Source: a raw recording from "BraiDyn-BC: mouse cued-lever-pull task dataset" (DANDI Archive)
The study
An open dataset of 25 water-restricted, head-fixed mice imaged over 15 sessions while learning to pull a lever with the right forelimb within 1 s of a tone for water. It was collected to relate cortex-wide activity to movement and to behavioural change during learning.

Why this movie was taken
It is one routine excerpt of many, not chosen for its content. The female VGluT1-Cre::Ai162 mouse (122 days old) expresses GCaMP6s in excitatory neurons; dorsal cortex is imaged through intact skull, giving population signals, not single cells. Olfactory bulbs are at top, visual cortex at bottom, left hemisphere on the left. Left panel: blue-excited fluorescence. Right panel: blue minus violet dF/F, brighter = more active, relative to each pixel's 25th percentile in this clip (-9.2% black to +46.0% white); some blood-flow signal may remain on vessels. The clip runs 0-59.4 s, 199 frames, each averaging 9 raw frames (about 0.3 s), so faster events are blurred. No spatial scale. Tones (0.2 s) at 3.9, 8.3, 13.3, 17.7, 22.5, 27.0, 31.4, 36.4, 41.0, 45.2, 49.4, 54.2 and 58.7 s were all missed; no pulls, licks or water recorded. Load-sensor movement was 0.3-0.6 of session average, highest at 52-54 s.

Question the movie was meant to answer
Does cortical activity change during the clip, where and when, and does any change relate to the tones or body movement?

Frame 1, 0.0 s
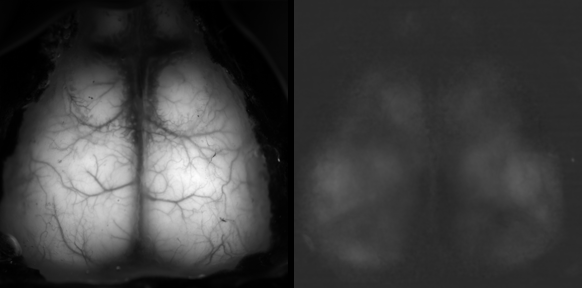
Excitatory neurons across the dorsal cortex are being read out together here, from frontal motor areas behind the olfactory bulbs, through somatosensory cortex, to visual cortex at the back. When these VGluT1-lineage cells fire, calcium enters and binds GCaMP6s, so local fluorescence follows the summed activity of cell bodies and neuropil, lagging spikes and decaying over roughly a second. Callosal connections and shared thalamic and neuromodulatory drive usually keep the two hemispheres in step. Arteries and veins absorb light and form the dark branching pattern over the tissue, which is why the violet signal is subtracted.

In a mouse that has learned the task, a tone would be expected to recruit auditory and then motor circuits for a right forelimb pull, controlled mainly by the left hemisphere. This mouse will miss all 13 tones, so the clip tests whether tones or body movement alter cortical activity without the learned action.

At the start, before any tone, the cortex is modestly active. Lateral and more medial patches, probably whisker/face and limb somatosensory cortex, sit slightly above baseline on both sides, with weaker signal in left medial frontal and left posterior, probably visual, cortex. Midline cortex stays near baseline. This roughly symmetrical pattern probably reflects spontaneous or movement-related activity.

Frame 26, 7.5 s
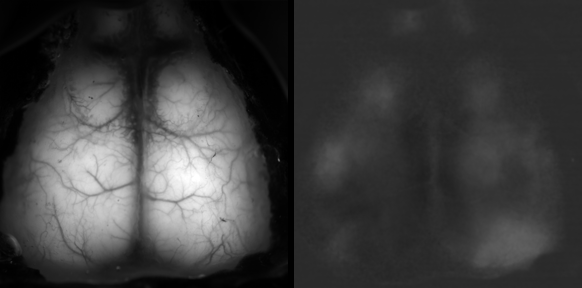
The cortex is moving through a series of network states within seconds. At 0.6–1.5 s anterior cortex dips while a right lateral, probably whisker, patch stays active. At 1.8 s medial frontal (probably secondary motor) cortex jumps to about 15% on both sides, with lateral cortex active too, right more than left, and by 2.4 s it is back near baseline. After a widespread low at 3.0 s, excitatory populations along the midline, retrosplenial and medial frontal, become active together at 3.3–3.6 s. The tone comes at 3.9 s, so it cannot have started this, and midline activity is already falling. Visual cortex, right more than left, rises by 4.5 s while the midline drops, and the midline pattern then returns at 5.1 s, as strong as before. An indirect tone effect on visual cortex is possible, but one event cannot show it.

By 6.3 s frontal motor and lateral, probably face/whisker, areas are active on both sides while limb cortex is low; a left lateral patch is strongest at 6.9 s. Right visual cortex surges to about 21% at 7.2 s and still dominates at 7.5 s, so the hemispheres are no longer matched.

Retrosplenial and medial frontal areas are strongly interconnected and often co-activate in resting mice, so spontaneous network activity is likely. Small movements or changes in arousal could also contribute.

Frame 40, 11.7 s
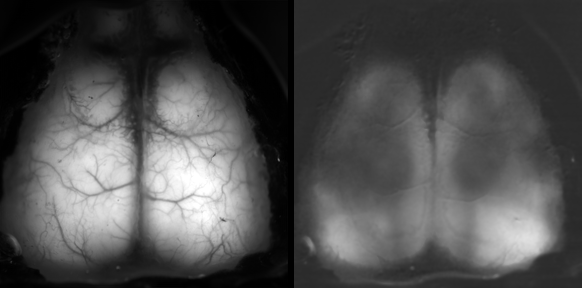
Excitatory cortex is alternating between an anterolateral state and a posterior-midline state. At 8.1 s, as the 8.3 s tone approaches, frontal motor and lateral face/whisker areas are active while visual and retrosplenial cortex are low. Visual cortex begins to rise at 8.4 s and by 9.0 s is strongly active in both hemispheres, more on the right, with weaker midline and frontal activity. It dims by 9.9 s, when anterolateral frontal cortex peaks, surges again at 10.5 s on the right, and fades by 11.1 s as frontal-lateral areas recover, right more than left. A larger visual and retrosplenial rise follows within 0.6 s, reaching about 24% on the left and 36% on the right at 11.7 s. Central limb somatosensory cortex stays comparatively quiet in all three visual surges.

The 9.0 s surge starts just after the tone, from low visual activity, so a tone-related contribution is possible. However, similar or larger surges at 10.5 and 11.7 s come 2.2 and 3.4 s after it, so the tone is not needed. Spontaneous visual-retrosplenial coupling, arousal or eye movements are plausible drivers. Slight brain motion accompanies the 11.7 s surge; with residual blood-flow signal it could add to the size, but would not easily explain such an area-specific rise.

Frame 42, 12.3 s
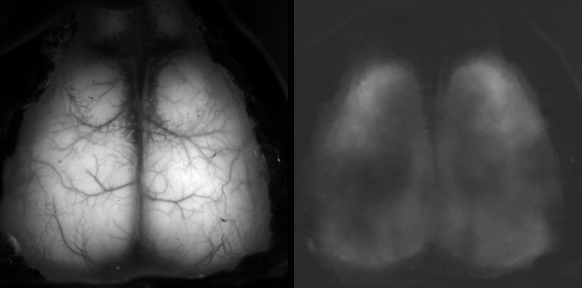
Excitatory activity swings from the posterior-midline state back to the anterolateral one, with no tone near: the last was about 4 s earlier and the next is 1 s away. Visual cortex on both sides has dimmed clearly by 12.0 s and is only weakly above its surroundings by 12.3 s, while retrosplenial cortex fades with it. Over the same 0.6 s, frontal motor cortex brightens bilaterally, slightly at 12.0 s and more strongly at 12.3 s, with activity extending back into lateral, probably face/whisker, cortex. Limb somatosensory cortex stays low throughout.

Because GCaMP6s clears slowly, so steep a fall suggests that visual firing dropped sharply around or soon after 11.7 s. The vessel edges fade along with the surge, so a small brain movement or blood-flow residue may have added to its size, but neither would readily explain the opposing frontal rise. Spontaneous network switching or a small face or whisker movement could drive that rise; a tone response is unlikely.

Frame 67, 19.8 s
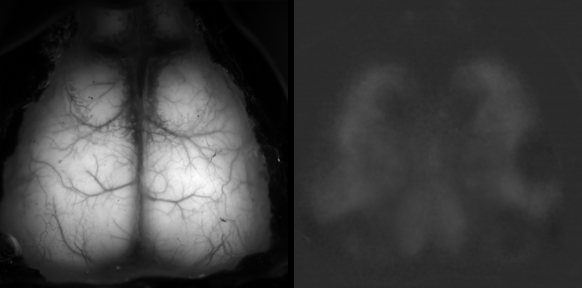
Activity passes from the anterolateral state into midline and somatosensory states before the cortex quiets. Retrosplenial cortex is steady at about 8% until the 13.3 s tone and roughly doubles by 13.5 s, left more than right, as frontal signal falls. That timing allows a tone contribution, although similar midline activity preceded the 3.9 s tone. At 14.4 s medial frontal and lateral whisker/auditory cortex are active together on both sides with retrosplenial cortex, and central and lateral somatosensory activity persists at 14.7 s while visual cortex is low.

By 15.3 s anterior lateral cortex is below baseline, deeper on the right, before frontal cortex recovers by 15.9–16.8 s. A focal left lateral patch, in posterior whisker or neighbouring auditory cortex, appears by 17.1–17.4 s with medial frontal cortex. It precedes the 17.7 s tone and peaks around it, so a right whisker movement or touch, or spontaneous sensorimotor coupling, fits its onset better than hearing. Activity broadens to midline and limb cortex on both sides at 18.0 s.

At 18.6 s the patch has faded and probable limb cortex and visual cortex are modestly active. By 19.8 s activity is low, leaving faint retrosplenial and frontal-to-lateral bands, with no sustained tone response.

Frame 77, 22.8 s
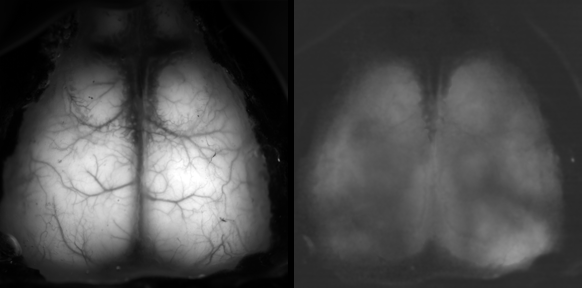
The cortex falls into a brief trough and then reactivates in sequence, from anterior and midline areas to visual cortex. By 20.7 s, frontal motor and lateral face/whisker populations are below baseline, more deeply on the right, which suggests reduced excitatory firing. Retrosplenial and anterolateral cortex recover by 21.3 s while visual cortex is low on both sides. By 21.9 s, activity spans frontal, lateral and midline cortex bilaterally, and visual cortex begins to join at 22.2 s. At 22.5 s right visual cortex surges to about 35% while the left reaches only 9%, and by 22.8 s the surge has already fallen by almost half.

The sequence and the first visual rise precede the 22.5 s tone, but the steep surge falls in the 0.3 s that begins with it. The tone therefore did not start the sequence but may have boosted its last step. Slight brain motion at 22.5 s leaves a small movement possible too; a spontaneous low-to-high transition or arousal change could also produce it. Unlike the earlier alternation, frontal, midline and visual areas are now active together. The right visual bias recalls 7.5 and 9.0 s and may reflect unequal visual drive or local excitability.

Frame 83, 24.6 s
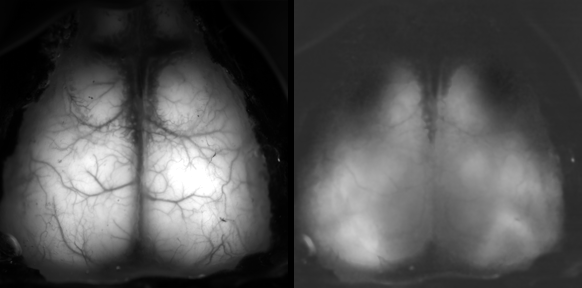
Excitatory activity reorganizes into a broad bilateral state that builds for over a second and opposes posterior to anterolateral cortex. The right visual surge has largely collapsed by 23.1 s. Medial frontal (probably secondary motor) and lateral, probably whisker, cortex then strengthen on both sides by 23.4–23.7 s. Visual cortex follows from 23.7 s and peaks at 24.6 s, left more than right, as activity spreads through somatosensory cortex. Meanwhile anterolateral frontal cortex fades and dips slightly below baseline on both sides, and the retrosplenial band loses its prominence.

The left visual lead argues against the fixed right-sided excitability I suggested earlier. The slow, multi-area build after the 22.5 s tone does not look like a direct auditory response, but a delayed arousal or whisker-movement response remains possible. The opposition between medial frontal and anterolateral cortex, near orofacial motor areas, may reflect reduced drive or local inhibition; in trained mice a whisker stimulus can excite whisker sensorimotor areas while orofacial cortex is suppressed (PMC8285666). The absence of licking does not explain it, because earlier anterolateral activity also came without licks. Residual blood-flow signal could deepen the dip.

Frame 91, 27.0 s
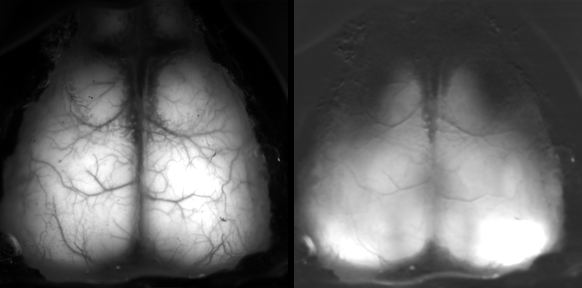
Cortex shifts from a somatosensory state to its strongest visual surge so far. The bilateral somatosensory activity at 24.9 s weakens by 25.5 s. Probable limb cortex then strengthens on both sides at 25.8–26.1 s, with a band reaching lateral cortex, while visual cortex dims behind it. Anterolateral frontal cortex partly recovers at 25.8 s, then falls again as the visual surge develops, repeating the opposition seen at 24.6 s.

The surge begins by 26.4–26.7 s at the posterolateral edge of right visual cortex. By 27.0 s it fills much of that area beyond the display limit, left visual cortex has joined, jumping from about 20% to 45%, and parietal and somatosensory cortex are raised. The right-sided onset precedes the 27.0 s tone, so the tone cannot have started it, but the bilateral jump falls in the 0.3 s that begins with the tone, so it could have amplified it. Synchronous spontaneous visual activity, visual input or an arousal change are also possible drivers. The largest brain displacement so far accompanies the surge; the movement could add signal but would not easily explain so regional a rise.

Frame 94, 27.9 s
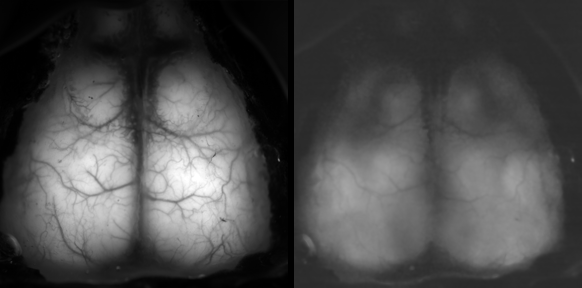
The visual surge holds for about half a second, then shuts down, and excitatory cortex returns to a lower, more even state. At 27.3 s both visual areas remain near their peak, although the strongest part on the right has shrunk toward its posterolateral edge. By 27.6 s both sides are still high, at about 35%, and only by 27.9 s have they fallen to about 20%. GCaMP6s decays slowly, so visual firing probably fell sharply after about 27.3 s, perhaps through local inhibition or synaptic fatigue. The brain displacement fades over the same period, so movement may have inflated the surge and steepened the fall.

Lateral and central somatosensory patches now stand out on both sides, including a right lateral patch near whisker or auditory cortex. That patch was already active at 27.0 s and has dimmed, so it is unmasked rather than tone-evoked. Anterolateral frontal cortex rises from its dip only at 27.9 s, again opposing visual cortex. No left-biased motor activation follows the tone, consistent with the miss.

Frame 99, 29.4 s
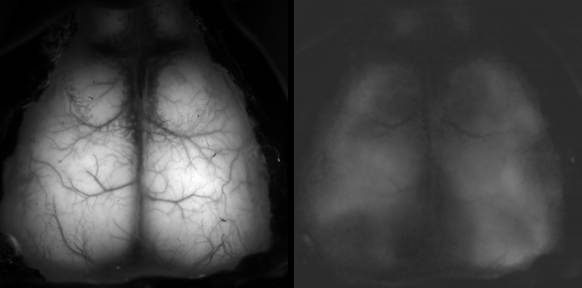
Excitatory activity shifts from somatosensory cortex into an anterolateral state, then declines, while the hemispheres split over visual cortex. By 28.2 s, central and lateral somatosensory cortex strengthens on both sides as visual cortex keeps dimming, but anterolateral frontal cortex dips again. The recovery I noted at 27.9 s was therefore brief, and with visual and anterolateral areas low together until 28.5 s, their opposition is not strict.

Frontal and lateral, probably orofacial/whisker, cortex recovers bilaterally at 28.8 s. At 29.1 s right visual cortex reactivates from the same posterolateral edge that led the 26.7 s surge, while left visual cortex stays low. This suggests a locally excitable site or one-sided visual drive that failed to recruit its partner, perhaps because callosal input was too weak.

By 29.4 s most areas have faded and retrosplenial cortex is low, leaving right visual and lateral activity. The visual rise comes about 2 s after the tone, so spontaneous activity remains likelier than an auditory response.

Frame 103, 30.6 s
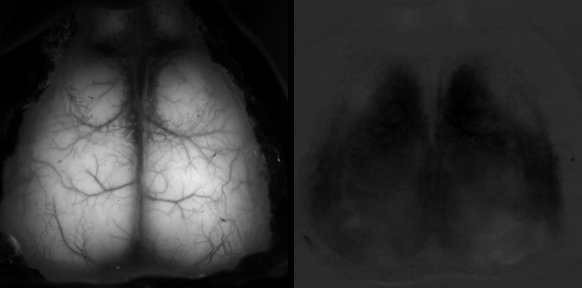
Excitatory cortex passes from a bilateral visual surge into a widespread trough within about 0.6 s. Left visual cortex joins the right by 29.7 s, so its partner was recruited late rather than not at all, correcting my 29.4 s note. That lag is too long for direct callosal conduction, so a slower network spread or shared drive is likelier.

By 30.0 s both visual areas are active, the right about twice as strongly, with posterior midline cortex raised, while frontal and somatosensory activity already falls. By 30.3 s visual activity has collapsed and medial frontal cortex is below baseline, with anterolateral frontal cortex briefly spared. By 30.6 s frontal, lateral and central areas are low on both sides; right visual cortex stays nearest baseline.

The raw fluorescence dims too, so the trough is not produced by the violet subtraction alone, but blood absorption also dims raw signal. A synchronized drop in firing is likely, perhaps a low-arousal down state, with residual blood flow possibly deepening it. It comes 3.6 s after the last tone and before the next, so a direct tone effect is unlikely.

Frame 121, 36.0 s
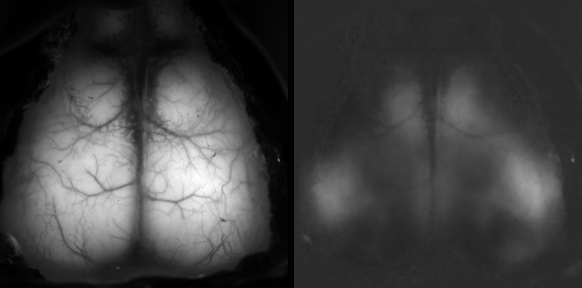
A trough of excitatory activity deepens in two steps, shifts backward across both hemispheres, and is followed by an active state along a similar route. After slight relief at 30.9–31.2 s, especially in parietal and medial visual strips, frontal and lateral cortex are well below baseline at 31.5–31.8 s while the olfactory bulbs rise slightly. Anterolateral cortex recovers briefly at 32.1 s, leaving a diagonal low band from medial frontal to posterolateral cortex. It falls again by 33.0 s, when cortical activity as a whole is lowest, and at 33.3 s the low zone sits posterolaterally, deeper on the right. Frontal and lateral, probably orofacial/whisker, areas reactivate at 33.6 s, about 8–11%, while right posterior cortex stays low beyond 34 s. By 36.0 s anterolateral areas have quieted, while medial frontal and posterolateral whisker or auditory patches are strong on both sides.

Lasting about 3 s and moving, the trough fits a wave of reduced excitability, perhaps arousal-linked, better than the brief down state I suggested; residual blood flow could contribute. It began before the 31.4 s tone, although its deepening spans that tone, and the final patches precede the 36.4 s tone. As at 17.4 s, whisker sensorimotor coupling is plausible, now bilateral.

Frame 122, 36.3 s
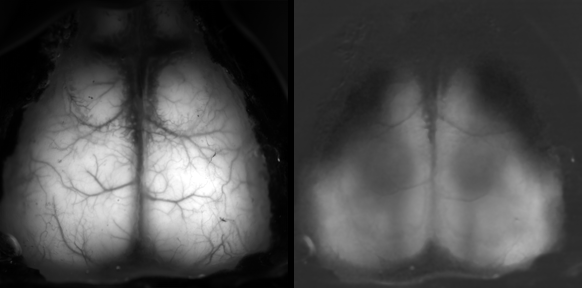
Excitatory activity spreads within one 0.3 s sample from isolated lateral patches to nearly all of posterior cortex on both sides. Visual cortex, quiet at 36.0 s, is now strongly active, and retrosplenial and parietal cortex rise with it, while the lateral whisker or auditory patches merge into this field and lose their sharp peaks. Medial frontal cortex stays active, but anterolateral frontal cortex drops below baseline bilaterally, again opposing visual cortex as at 24.6 and 27.0 s. Limb somatosensory cortex remains a quieter island in each hemisphere.

The spread is too symmetrical and simultaneous to follow a single pathway at this sampling; shared thalamic or neuromodulatory drive is probable, with recurrent retrosplenial-visual coupling and, anterolaterally, local inhibition or withdrawn drive. The 36.4 s tone may fall within this averaged frame, so a contribution cannot be excluded. However, the lateral patches preceded it, and auditory cortex does not stand out, so spontaneous recruitment or an arousal change fits better.

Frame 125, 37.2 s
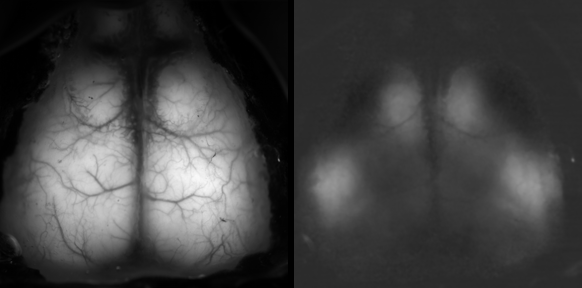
The broad posterior surge collapses, leaving excitatory activity in two paired hubs: lateral whisker or auditory cortex and medial frontal, probably secondary motor, cortex. By 36.6 s visual cortex is already dimming while both hubs brighten; by 36.9 s visual and retrosplenial cortex have largely faded, and by 37.2 s they are near baseline. The quiet limb islands disappear mainly because their surroundings fall. The hubs closely resemble the 36.0 s pattern, so the posterior surge was probably a brief event superimposed on a longer-lasting lateral-frontal network. Whisker sensory and motor areas are reciprocally connected, so recurrent excitation or ongoing whisking could sustain them.

The lateral brightening follows the 36.4 s tone, so a small auditory contribution is possible, but the patches were active before it, and no left-biased motor response appears. Anterolateral frontal cortex recovers only partly as visual activity disappears, so visual activity alone does not explain its suppression.

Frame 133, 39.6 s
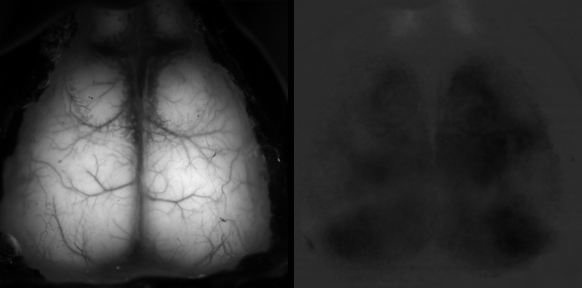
The paired lateral-frontal network runs down, and excitatory cortex sinks into another widespread trough. Both hubs are still strong at 37.5 s, about 13–15%, fall in parallel on both sides to about half by 38.1 s, hold near that level with small swings, and fade by 39.3 s. They outlast GCaMP6s decay, so continued firing probably sustained them, and their shared decline fits coupled whisker or auditory and secondary motor populations. Anterolateral frontal cortex returns to just above baseline by 38.1–38.4 s as the hubs weaken, so its suppression may have been tied to this network more than to visual cortex.

The trough opens together in the paired limb somatosensory areas and posterolateral visual cortex at 38.1 s, then takes in the hubs by 39.6 s, deepest over right visual and right frontal-central cortex. Unlike the 31.5 s trough, it does not begin frontally, although the olfactory bulbs again rise slightly. Its distance from the low near 31–33 s suggests recurring arousal changes, but the spacing of lows so far is too irregular to call a rhythm, and vasomotion could contribute. No tone falls in this interval.

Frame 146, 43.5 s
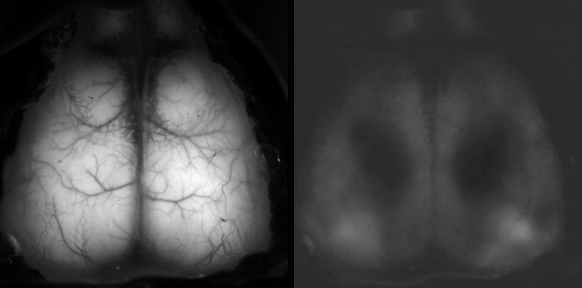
Excitatory cortex leaves the trough unevenly, and the coupled lateral and medial frontal hubs swing down and up before settling active. At 40.2 s anterolateral frontal, probably orofacial motor, cortex is active on both sides while medial frontal and lateral cortex are low, which supports the opposition between this region and the hubs suggested at 38.4 s. The hubs rise weakly at 40.5 s and fall again; by 41.4 s both pairs are below baseline, more extensively on the right.

The tone at 41.0 s is therefore followed within 0.4 s by a low in the lateral whisker/auditory region, opposite to a simple auditory response. At 42.0 s the left lateral patch and medial frontal cortex become weakly active together, the left lateral patch persists at 42.3 s, and all fade by 42.6 s. By 42.9 s both hub pairs are active on both sides, which fits shared drive or reciprocal coupling better than a one-way relay. By 43.5 s activity has moved to posterolateral visual cortex, with a weaker ring around quiet limb areas, repeating the hub-then-visual order of 36.0–36.3 s more slowly. Anterolateral cortex is modestly active this time, so visual surges do not require its suppression.

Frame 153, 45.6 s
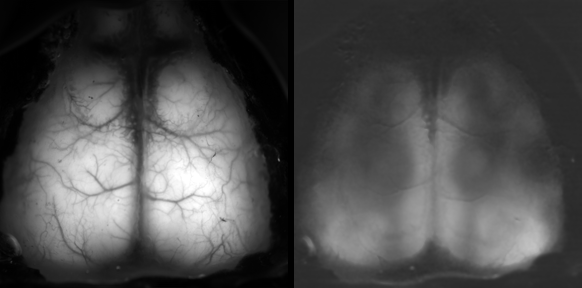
Excitatory cortex runs through the hub-then-visual sequence again, ending in a broad posterior surge. Visual activity fades by 43.8 s, and most areas are low at 44.1 s. By 44.4 s the lateral whisker/auditory and medial frontal hubs reactivate on both sides with retrosplenial cortex. By 45.0 s activity has moved to posterolateral visual cortex, right more than left, around quiet limb areas. It holds there until 45.3 s, then expands by 45.6 s through visual, parietal and retrosplenial cortex, while anterior lateral cortex dims.

The visual focus precedes the 45.2 s tone, but the expansion follows it, so the tone could have amplified an event already under way. Steep visual surges at 22.5, 27.0, 36.3 and 45.6 s all fall within about half a second of a tone. However, the tones at 31.4 and 41.0 s had none and the 11.7 s surge had no tone near it, so a tone is neither sufficient nor necessary. In other mice, sounds can raise visual cortex activity through small evoked movements and arousal (PMC9905016), which remains possible here, probably alongside recurrent visual-retrosplenial excitation. Slight brain motion also accompanies this surge and may inflate the peak.

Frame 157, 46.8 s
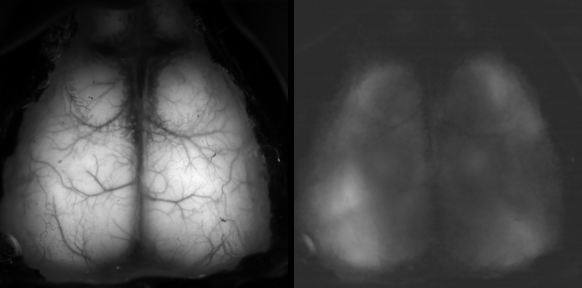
The posterior surge collapses from the midline outward, leaving excitatory activity in the left posterior-lateral cortex and in both anterolateral frontal areas. At 45.9 s visual and retrosplenial cortex are still strong and medial frontal cortex is raised, but the left lateral whisker/auditory region has joined. Retrosplenial and parietal signal fades through 46.2–46.5 s and is near baseline by 46.8 s. Right visual cortex shrinks back to its posterolateral edge while left visual cortex stays high, so the dominant side switches from right to left. A small right limb patch brightens briefly at 45.9–46.2 s.

The left lateral patch rises about 0.4–0.7 s after the 45.2 s tone, peaks near 23% at 46.5 s and persists beyond 1.5 s. Its slow, one-sided course fits right-whisker input or spontaneous activity better than a direct auditory response. Anterolateral, probably orofacial motor, cortex activates bilaterally by 46.8 s while medial frontal cortex has fallen to a low level, so the lateral patch is not locked to the medial frontal hub. A face or whisker movement could link these sites, although no licking was recorded.

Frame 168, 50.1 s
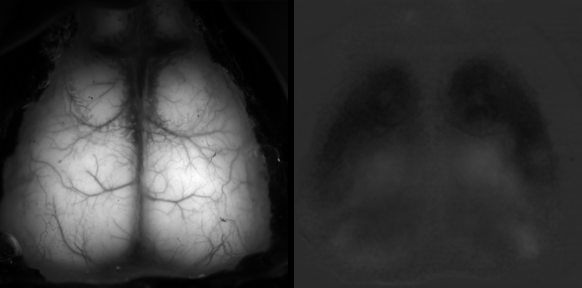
Excitatory cortex swings into the anterolateral state, then falls into another frontal-lateral trough. The left posterior-lateral patch halves by 47.4 s as both anterolateral frontal areas strengthen. By 48.0 s, activity spans frontal and lateral somatosensory cortex on both sides while retrosplenial and left visual cortex are near baseline and right visual cortex is slightly below it, the reverse of the 45.6 s surge. This contrast evens out by 48.6 s. At 48.9 s a right, probably limb, somatosensory patch stands out briefly, on the wrong side to represent the trained right forelimb.

Frontal and posterolateral visual areas are modestly active again by 49.2 s, before the 49.4 s tone, so the tone did not start this recovery. Activity then shifts to the limb areas at 49.8 s, and by 50.1 s frontal and anterior lateral cortex are below baseline bilaterally, with limb areas spared. This fall follows the tone, but earlier tones were not followed by such a frontal drop, so a spontaneous state change, possibly with an arousal or vasomotor component, is more likely than a tone response.

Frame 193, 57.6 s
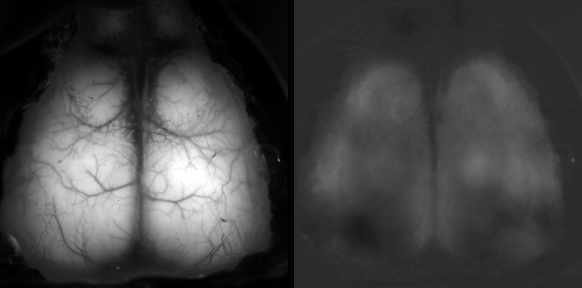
Excitatory activity falls into a long trough centred on the paired medial frontal and lateral whisker/auditory hubs, then recovers through visual and anterolateral states. After a first frontal-lateral low at 50.4 s and partial recovery, medial frontal cortex drops again at 51.6–51.9 s while limb somatosensory cortex rises to about 8% on both sides and the olfactory bulbs rise, perhaps with sniffing. Visual cortex follows at 52.2 s. By 52.5–52.8 s both hub pairs are far below baseline, falling together as they earlier rose together, which supports shared drive or coupling; across cortex the 31.5–33.3 s trough was deeper. By 53.7–54.0 s the low zone has moved posterolaterally, especially on the left, as in the 31–33 s trough.

Body movement is highest in this period, at 52–54 s. The bilateral limb and bulb activity fits a movement, which weakens my low-arousal explanation, although the trough began earlier. A persistently dark midline sinus suggests that blood-flow residue contributes.

Visual cortex rises at 54.6–54.9 s, right more than left, about half a second after the 54.2 s tone, and outlasts a second dip of the hubs at 55.8 s. Anterolateral, probably orofacial, cortex is active by 56.4 s and visual cortex falls below baseline by 57.0 s. By 57.6 s activity spans frontal and lateral cortex plus a right, probably limb, patch, while left visual cortex is low. A tone contribution to the visual rise is possible, but no left-biased motor response follows.

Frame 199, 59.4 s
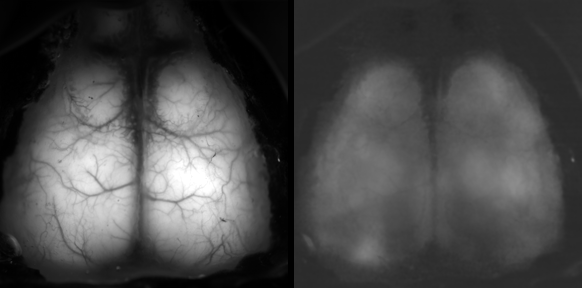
Excitatory cortex passes from a lateral somatosensory state through a bilateral visual surge to a more even state. Lateral, probably face/whisker, areas strengthen on both sides at 57.9 s, and by 58.2 s activity spans central and lateral somatosensory cortex, right more than left. Right posterolateral visual cortex surges by 58.5 s with a weaker left partner, and both are active at 58.8 s. Anterolateral frontal cortex stays active while the lateral whisker/auditory and medial frontal hubs dip, supporting their shared modulation and opposition to anterolateral cortex. Limb areas now stand above their surroundings, so they need not be quiet during visual surges.

The visual surge largely precedes the 58.7 s tone. By 59.4 s it has shrunk to a left posterior focus, while right central-lateral somatosensory cortex strengthens, with no left-biased motor response. Across the clip, posterior cortex averaged about 5 percentage points higher at 0.3–0.9 s after the tone than in the second before, rising after 11 of 12 tones. However, the ongoing swings are so large that this is not clearly beyond chance, and several of the rises began before their tone. Internal network dynamics and arousal remain the likeliest main drivers. The link to movement remains suggestive, resting mainly on the limb, bulb and frontal changes at 51.6–54 s.

